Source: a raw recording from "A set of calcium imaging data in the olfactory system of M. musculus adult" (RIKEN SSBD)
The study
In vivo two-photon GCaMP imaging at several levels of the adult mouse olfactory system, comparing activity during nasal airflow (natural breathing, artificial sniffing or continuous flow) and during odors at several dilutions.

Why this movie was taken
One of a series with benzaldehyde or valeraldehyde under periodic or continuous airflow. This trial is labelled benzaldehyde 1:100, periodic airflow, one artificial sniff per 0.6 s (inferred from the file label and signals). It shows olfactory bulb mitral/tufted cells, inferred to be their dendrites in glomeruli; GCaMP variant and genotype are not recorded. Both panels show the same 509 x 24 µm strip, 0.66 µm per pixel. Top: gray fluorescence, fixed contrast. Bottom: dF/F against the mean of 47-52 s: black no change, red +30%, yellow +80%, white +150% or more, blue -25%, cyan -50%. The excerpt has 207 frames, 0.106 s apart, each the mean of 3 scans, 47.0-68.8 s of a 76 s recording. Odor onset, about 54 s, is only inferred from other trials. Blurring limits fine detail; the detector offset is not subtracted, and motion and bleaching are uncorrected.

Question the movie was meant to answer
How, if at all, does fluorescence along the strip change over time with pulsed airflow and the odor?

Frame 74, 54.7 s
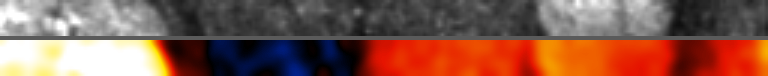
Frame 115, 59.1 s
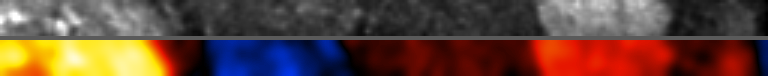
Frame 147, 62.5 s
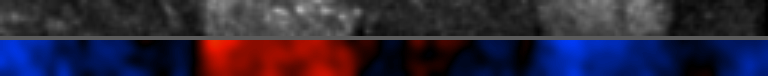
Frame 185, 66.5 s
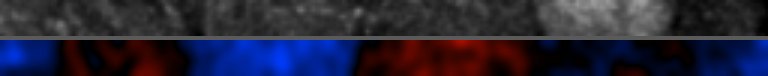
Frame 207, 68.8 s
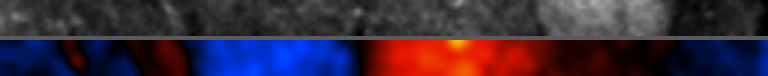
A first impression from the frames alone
Odor moves the outermost near-end tufts to a later pulse phase, and the lag persists for seconds after the response ends. Before odor this tissue peaks together with the broad territory. During odor it is near its low point at 58.6 s, when the broad territory is near its peak, and is highest about 0.3-0.4 s later. The notes measure a remaining lag of about 0.2 s at 62.5 s, at half the rhythm size, which drifts back by 66.5 s. Inference: the early airflow-driven component may be adapted or inhibited, leaving a later component that fades as the early one recovers. This would be a phase memory of odor rather than only a gain change. Residual odor is an alternative, though the mean level is then below the pre-odor mean.

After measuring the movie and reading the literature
Odor briefly mistimes an airflow-driven glomerular rhythm
In both of two benzaldehyde trials, mouse olfactory bulb tissue that the odor had excited went on pulsing with the airflow afterward, weaker and more than a third of a cycle late, and its timing nearly recovered over about five seconds; in both of two valeraldehyde trials the same tissue was excited equally but kept its timing.

Mitral and tufted cell dendrites pulse with airflow even without odor, each glomerulus at its own moment in the 0.6 s cycle. Does benzaldehyde change that moment in the left-end tissue, and does the change outlast the odor?

What is missing comes first. There is no blank trial, odor trace or axon imaging, and benzaldehyde and valeraldehyde trials were run in separate blocks on one strip. Cause is therefore untested, and odor is confounded with trial order.

During odor the claim fails. The outer tissue brightens but keeps its peak time within 0.02 s in 2 of 2 benzaldehyde trials. The broad territory advances by 0.08-0.09 s, so the relative lag is about 0.1 s, not 0.3-0.4 s.

After odor it holds, in 2 of 2 trials. The outer rhythm peaks 0.23 and 0.27 s late, then 0.04-0.05 s late by 66-68 s. Equal pre-odor windows vary by under 0.02 s, and two other territories stay within 0.04 s. Trend removal, window start and frame subset do not matter; a 0.5% error in period would change the lag by 0.05-0.06 s, but not the comparison with the broad territory. Motion, gamma, saturation and averaging do not explain it. After valeraldehyde, 0 of 2 trials shift by more than 0.03 s, although outer drive was equal (mean 459-470 in all four).

The change is more than delay. The component in step with the former rhythm becomes negative (-23±6, -21±8), against +24±4 and +15±6 after valeraldehyde. It is not a pure inversion: a late part of +23 accompanies it in both trials, and the two do not fade together. Size stays reduced, gain 0.35-0.39 at the end, so only timing nearly recovers. A weaker early peak alone cannot explain it, since fluorescence at the old trough is raised.

I favor an odor-specific after-effect that suppresses the recently driven glomerulus at its usual excited phase (0.45, inferred). Late-arriving residual benzaldehyde is a serious rival (0.3), as another laboratory saw small post-odor transients it ascribes to incomplete clearance. Against it, the odor itself was not delayed, and the late part grows during the first second. Sensory adaptation may contribute.

The nearest paper opened, PMC13066794, shows inverted post-odor amplitude patterns in mouse M/T glomeruli lasting seconds. What is left as new is the airflow phase and its difference between two equally driving odors. The probable source paper could not be read and may plot these traces.

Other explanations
1. RESIDUAL BENZALDEHYDE in tubing or mucosa arriving late each cycle (0.3). Missing test: odor trace. For: late fluorescence exceeds the pre-odor trough; fades in seconds; stickiness could explain odor specificity; PMC6597857 ascribes small post-odor transients to incomplete clearance. Against: odor itself drove the tissue with no delay; mean is below baseline; the late part grows over the first second (131: 15, 20, 24, 28; 130: 11, 25) and the first late peak is smaller than the next in 2 of 2. Recovery from undershoot could hide a decay, so not excluded.

2. SENSORY-NEURON ADAPTATION reducing and delaying airflow input (0.15; may overlap with the main explanation). Missing test: axon imaging. For: peripheral habituation (PMC4585128). Against: that lasts minutes after 30 s odor; rhythm size is reduced after valeraldehyde too (gain 0.38-0.59) without delay.

3. TRIAL ORDER rather than odor (0.05): 130-131 came before 132-135, so odor and order are confounded. Before odor, outer rhythm is 56 in both benzaldehyde and 40 in both valeraldehyde trials, and bright mean is halved, so state did differ.

4. LIGHT FROM A LATE GLOMERULUS (0.03): bright keeps amplitude 69-83 while the lag fades; dark gaps follow the early phase.

5. MOTION, CLOCK SLIP, FIT, GAMMA, SATURATION (0.02): checks.

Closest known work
NEAREST: PMC13066794 (opened). Awake mouse M/T glomeruli: odor ON and OFF responses are anticorrelated, and the inverted afterimage lasts seconds. Same: inverted, odor-specific after-effect in M/T dendrites. Left as new: the after-effect in the phase of an airflow rhythm, with one odor shifting and another, equally driving, not; the passages read report amplitudes, no airflow phase.

PMC7378796 (opened): odor-evoked phase advance in putative mitral cells during odor; resembles the broad territory here, not the post-odor lag.
PMC6597857 (opened): post-odor transients as likely incomplete clearance; phasic suppression by clean-air inhalation. Supplies the main rival.
PMC4585128 (opened): minutes-long peripheral habituation of response size.
PMC8059884 (opened): M/T suppression mostly accompanied by suppressed glutamate input; supports an input origin.
PMC3578271 (opened): OFF cells around glomeruli.
PMC5719977, PMC4672005, PMC6397952, PMC3027679 opened in part: adaptation, history, airflow; not this result in passages read. Patterson et al. 2013 odor afterimage: reference only, not read.

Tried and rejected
Lag of 0.3-0.4 s during odor: rejected; the single-frame comparison probably mixed the broad territory's advance with coarse sampling, 5.7 frames per cycle (inference).
Clock slip: other territories hold phase; but a 0.5% period error changes the absolute lag by 0.05-0.06 s, so the same-window comparison with broad is the safer number.
Trend removal, window start, odd/even frames: no effect on the result.
Unequal odor drive: rejected for outer tissue; inner tissue is driven less by valeraldehyde (270-311 vs 385-429).
Motion: first script failed; rerun gives at most 0.09 px at 0.6 s, similar before and after.
Processing: display gamma (0.222, 0.224 s without inversion); saturation about 2% of outer pixels in odor frames. Three-scan averaging acts alike on all territories in a frame, and the third harmonic aliases to about 4.4 Hz, away from 1.67 Hz (inference). Excerpting ends at 68.8 s, so full recovery cannot be seen. Baseline normalization was not used.
Withdrawn from my first draft: the 'gain-independent' 0.27 s difference as proof of a near-antiphase component, and 'returns to normal'.

